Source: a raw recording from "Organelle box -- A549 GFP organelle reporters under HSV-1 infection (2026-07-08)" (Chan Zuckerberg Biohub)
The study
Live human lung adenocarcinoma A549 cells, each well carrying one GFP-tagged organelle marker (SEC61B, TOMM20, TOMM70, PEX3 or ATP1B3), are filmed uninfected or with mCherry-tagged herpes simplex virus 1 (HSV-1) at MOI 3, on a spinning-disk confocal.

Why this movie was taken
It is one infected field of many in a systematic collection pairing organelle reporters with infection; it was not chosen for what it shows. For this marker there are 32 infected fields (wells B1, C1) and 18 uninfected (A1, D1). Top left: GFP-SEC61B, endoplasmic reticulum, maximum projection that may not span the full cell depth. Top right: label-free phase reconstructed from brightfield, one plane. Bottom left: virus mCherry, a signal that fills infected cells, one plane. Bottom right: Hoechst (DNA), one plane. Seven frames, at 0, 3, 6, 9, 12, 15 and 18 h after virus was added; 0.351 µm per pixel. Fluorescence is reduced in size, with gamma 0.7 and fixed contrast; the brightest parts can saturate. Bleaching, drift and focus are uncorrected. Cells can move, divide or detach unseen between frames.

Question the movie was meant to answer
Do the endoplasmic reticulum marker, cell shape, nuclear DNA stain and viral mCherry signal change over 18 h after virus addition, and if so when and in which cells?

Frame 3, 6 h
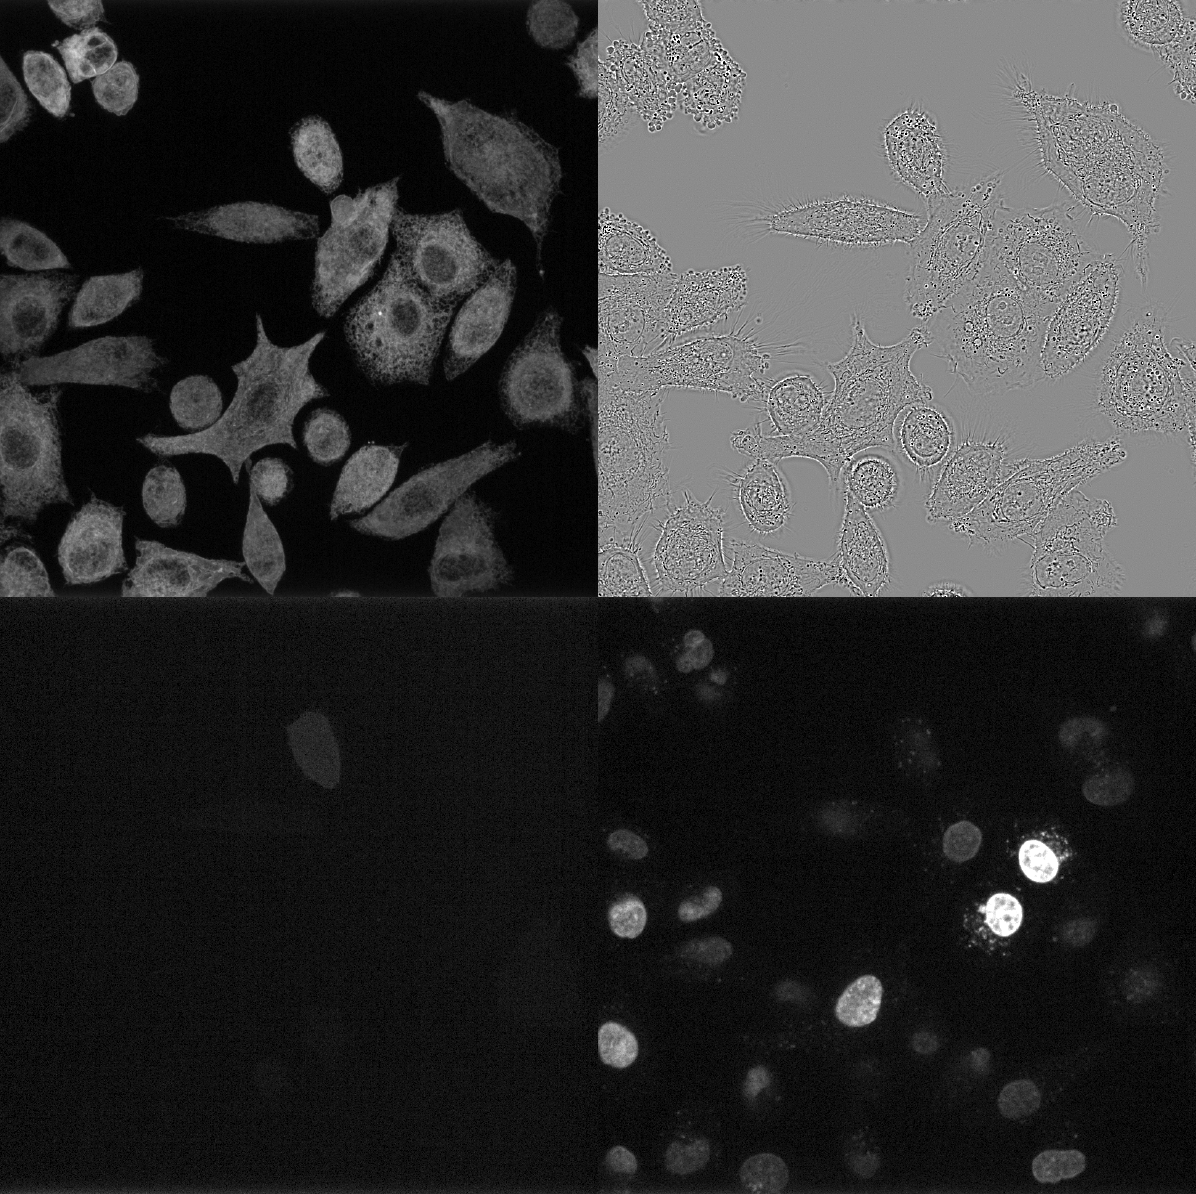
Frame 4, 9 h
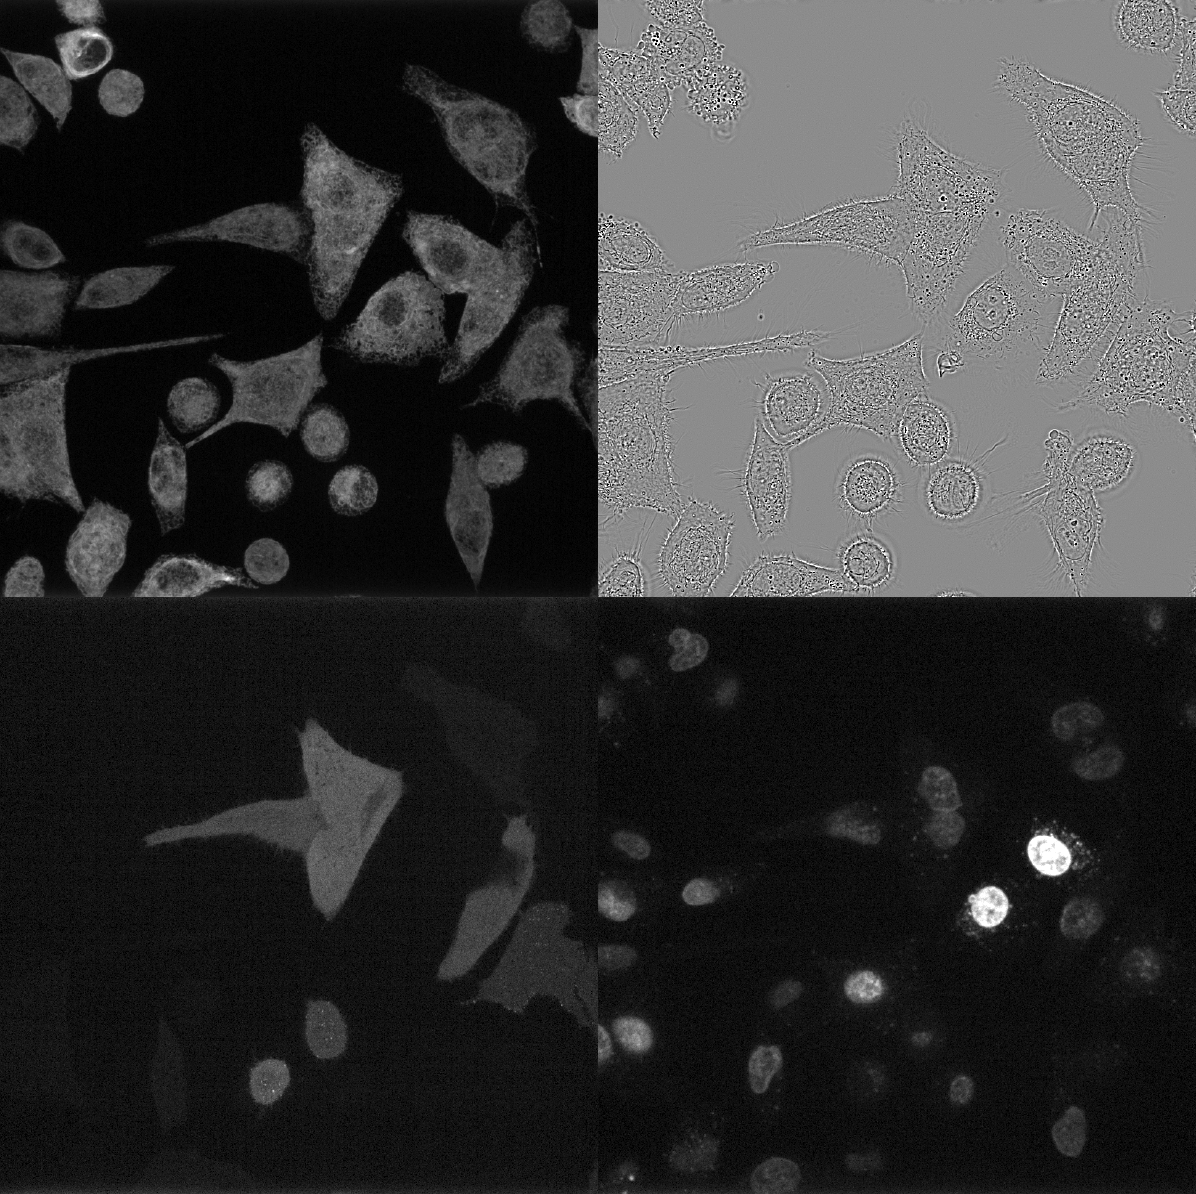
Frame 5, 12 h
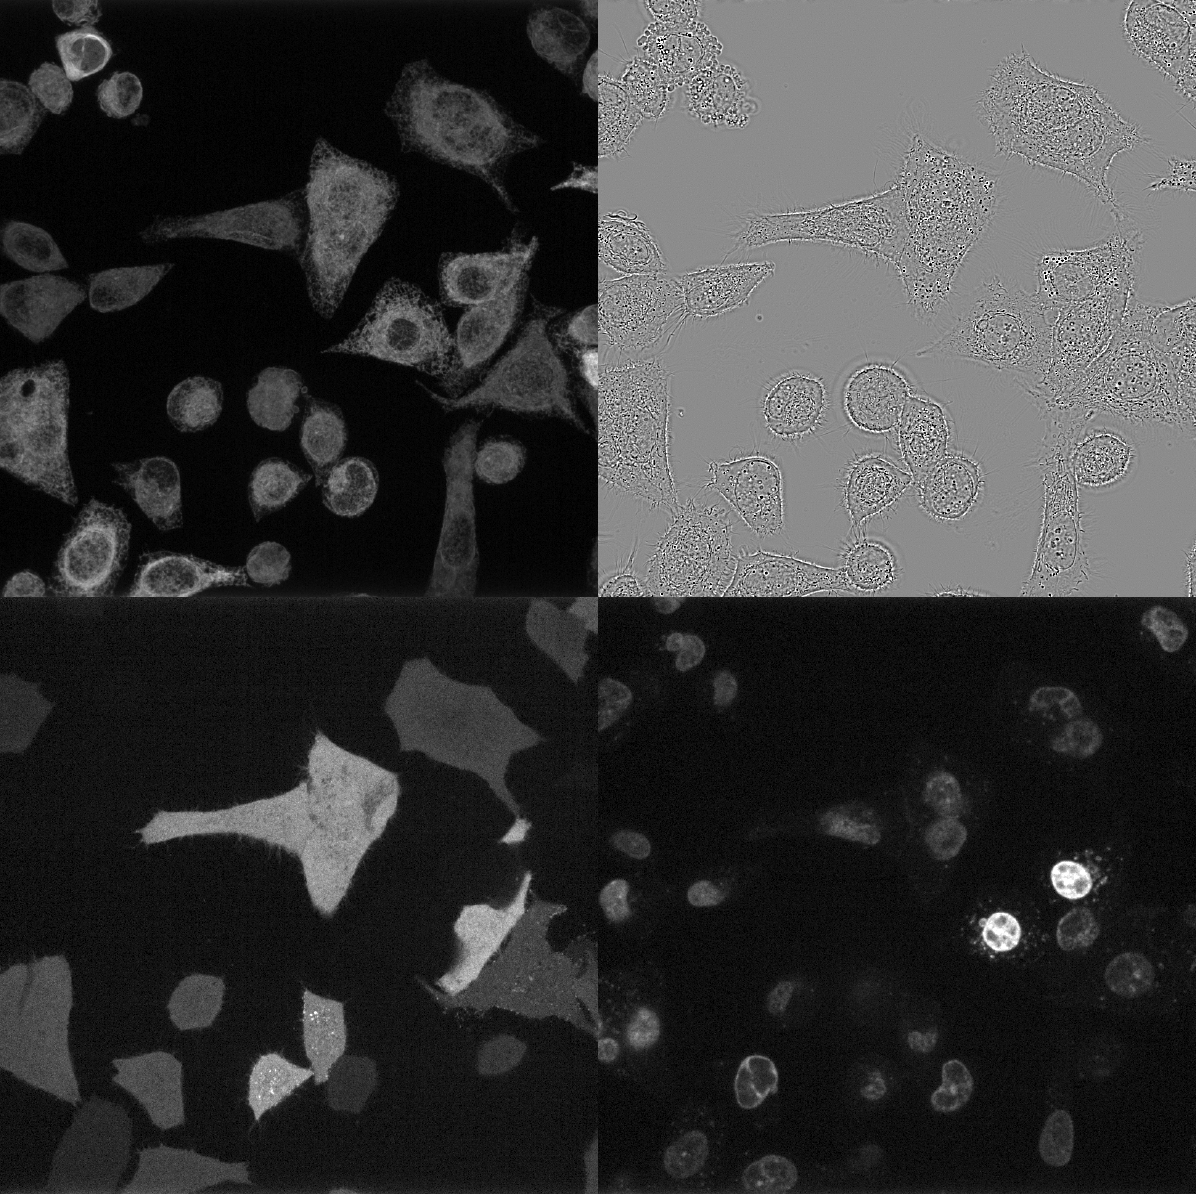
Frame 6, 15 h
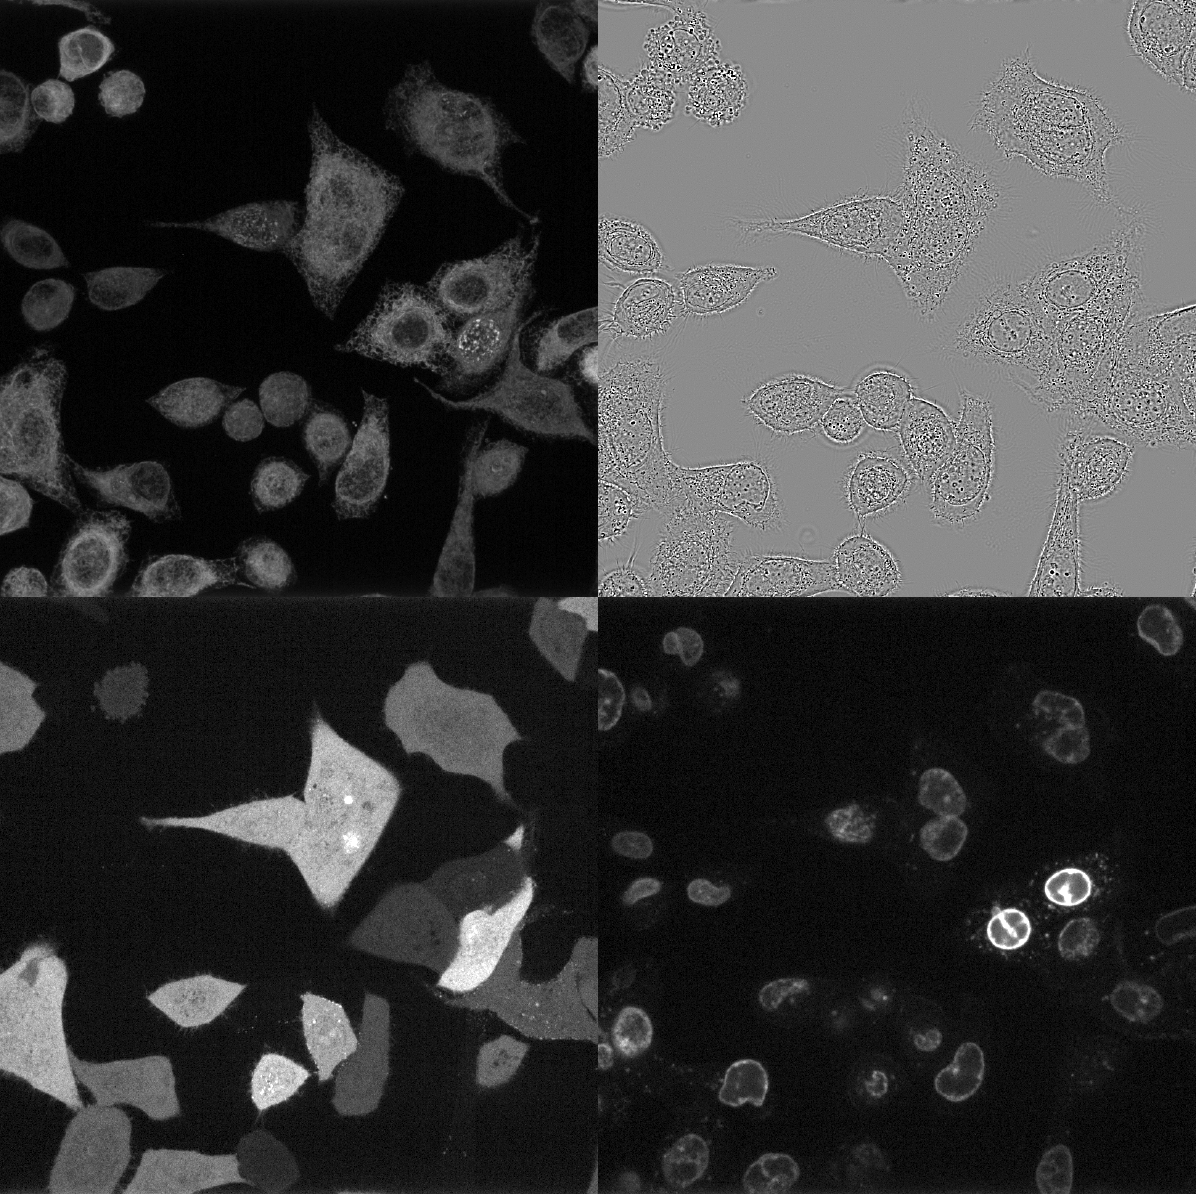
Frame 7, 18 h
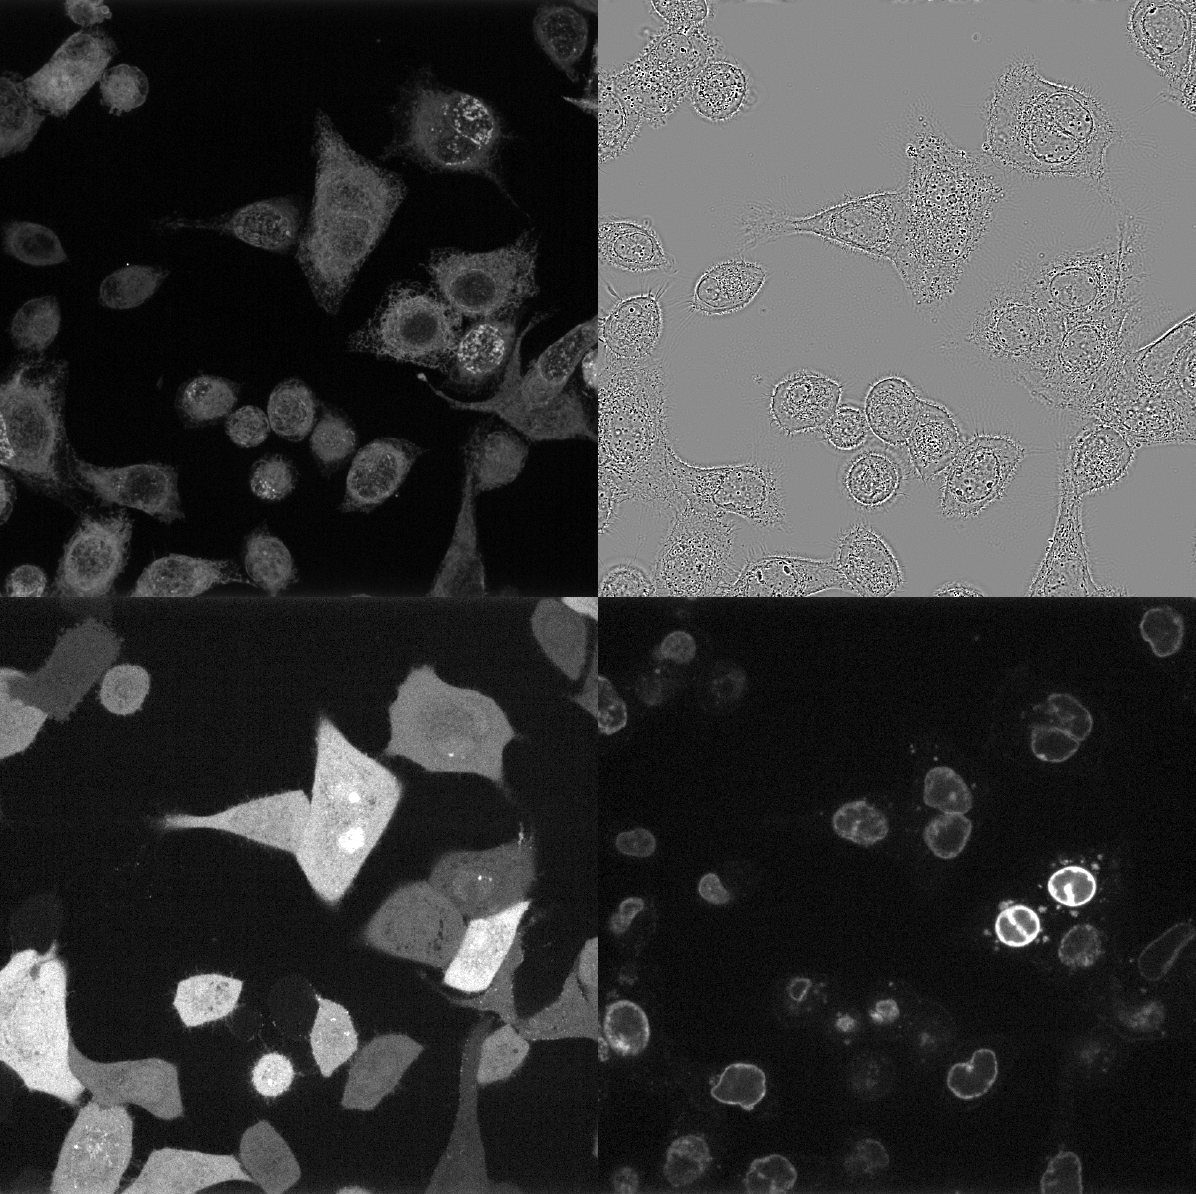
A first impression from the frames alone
SEC61B gathers into puncta and curved strands over nuclei in selected cells, out of step with viral reporter level. Seen: GFP-SEC61B forms bright puncta over the nuclei of the compact and tapered cells at 15 h. At 18 h the binucleate cell has puncta and short curved strands over its nuclei while its peripheral ER dims, with its mCherry-filled area kept. The two-nucleus body was positive earlier and is much brighter, but lacks them. Known: the outer nuclear membrane is continuous with the ER, and herpesvirus egress can fold nuclear membranes. Inference: a translocon marker may be drawn into folded or invaginated nuclear membrane at a particular infection stage, or stacked as ER whorls above the nucleus. Reporter brightness alone does not predict it. Accumulation over the nucleus with peripheral loss in the same cell suggests redistribution, but total signal was not shown to be conserved.

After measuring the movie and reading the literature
ER marker clumps over nuclei late in herpes infection
Eighteen hours into herpes simplex infection, a tagged protein of the endoplasmic reticulum formed bright specks over about a third of nuclei (43 of 114 in four infected fields, against 2 of 84 in two uninfected ones), and the strength of the viral signal only loosely predicted which.

Not testable here: the depth of the specks, and whether they are folded nuclear membrane. GFP is a maximum projection and Hoechst a single plane, so folds, invaginations and ER lying on the nucleus look alike.

What is seen: SEC61B, part of the ER protein-import channel, normally marks a reticulum dim over the nucleus. At 18 h, 43 of 114 nuclei in four infected fields carry five or more bright specks, against 2 of 84 in two uninfected fields. In shuffled crops I scored 14 of 48, 0 of 32, and 0 of 16 for infected cells at 3 h. All three other infected fields show cases, though one gave only 1 of 15 crops. The detector fires on 6-9% of nuclei at 0-3 h, nuclei within a field are not independent, and controls were not matched for cell shape.

In the main movie, 3 of 3 named cells develop specks and the two-nucleus body does not. Peak GFP about doubles in two; in the tapered cell the rise is small and fades. Projection or local normalisation could exaggerate contrast, but would not readily double peaks while neighbours stay smooth. Saturation and mCherry bleed-through are unlikely.

Speck density is highest in the micron inside the Hoechst edge and falls outside, and one strand follows the seam between touching nuclei. This favours envelope or membrane against it. Selection on nuclear specks, a weaker rim peak in controls, and no positive GFP-Hoechst correlation weaken that.

Redistribution rests on 1 cell: from 15 to 18 h total GFP changes by 2% while signal shifts toward the nucleus. From 12 to 15 h it falls 19% without nuclear gain, and the two-nucleus body dims without specks.

'Out of step with reporter' needs narrowing. The two-nucleus body outshines only 1 of the 3 cells clearly. Across fields the positive share rises from 1/13 to 14/25 with mCherry, a weak but real trend; the correlation with peak contrast is weaker still. A stage-specific cause is untested.

No paper accompanies the record. The nearest paper opened shows folded, enlarged nuclear membrane in HSV-1 by electron microscopy; KSHV turns an ER protein into nuclear puncta. Against simple extension, CHMP4B puncta in HSV-1 excluded calnexin. The key paper on ER architecture in HSV-1 could not be opened. What is left as new is live SEC61B clustering at some nuclei. I rate it a new case of a known kind; the archive's stacks could settle location.

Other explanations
1. ER patches, whorls or aggregates above, below or beside the nucleus (about 20%). For: the projection cannot exclude it. Against: nuclear restriction and the nuclear seam, in one cell.
2. Rounding, stress or cell death compacting the ER (about 10% as the whole cause). For: many infected cells shrink and round up, and controls were not matched for shape or thickness. Against: the binucleate cell stays spread (mCherry area 11560, 10896, 11813 px); uninfected rounded cells show large blobs rather than fine nuclear puncta.
3. Projection or normalisation (<5% as the whole cause). For: a maximum projection superimposes all depths, and a falling local median raises relative contrast. Against: absolute peaks about double in the binucleate and compact cells; neighbours in the same frames stay smooth. In the tapered cell this rival is not excluded.
4. mCherry bleed-through or saturation (<3%). Against: correlations near 0 and no saturated puncta in the measured cells.
5. Clustering of the tagged SEC61B alone rather than of ER membrane. Compatible with the main reading; untested, no other ER marker.

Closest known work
Nearest opened: PMC6584977 (passages). Same: HSV-1 enlarges the nuclear surface and adds folded nuclear membrane. Differs: EM of fixed Vero cells, no SEC61B, no single-cell timing. Left as new: SEC61B-GFP puncta at nuclei followed live in single cells, with a weak relation to reporter level.
Nearest not readable: PMC5446647, Maeda et al. 2017 (not in the open collection). Title: UL34 regulates global ER architecture in HSV-1-infected cells. PMC9262197 cites it, with another paper, for ER condensation around the nuclear rim. It may already show this.
Others, opened at passages:
- PMC12548478: in KSHV, VAPA changes from mainly peripheral ER to puncta and tubules through the nucleus. Closest in appearance; other virus, protein and time scale.
- PMC6107581: CHMP4B puncta at the nuclear rim in HSV-1 associated with lamin A/C, not with the ER protein calnexin; invaginations on CHMP4 depletion. Speaks against assuming that ER proteins follow such puncta.
- PMC9262197: HSV-1 soft X-ray tomography; perinuclear particles and envelope bulges, no ER label.
- PMC8412291: HSV-2 egress complex deforms nuclear envelope in transfected cells.
- PMC6406291: VAPB at nuclear envelope in HSV-1; no calnexin puncta in the passages read.
- PMC8146395: review of HSV-1 nuclear egress and invaginations.
- PMC6080407 (opening and part of Methods): ER-Golgi transport of virions, no SEC61B seen.
- PMC7948757: chosen words gave no match; ER content not checked.

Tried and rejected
A lax detector (0.30 contrast, whole cell) did not separate infected from uninfected fields by total spot density (main 59.7 v controls 36.5 and 47.9 per 10,000 px at 18 h, but other infected fields 48.8, 48.9 and 69.5), because ER texture was counted. Nuclear enrichment did differ (infected 1.07-1.29, controls 0.57-0.68 at 18 h). Replaced by a per-nucleus threshold, chosen after seeing the images, and shuffled crops. The crop reader had already seen full sheets and could recognise some cells, so scoring was only partly blind. The two-nucleus reference mask merged with neighbours at 18 h (area doubled) and is not used as a bleaching control. Not run: shape-matched controls, time since reporter onset for all cells, remaining fields.

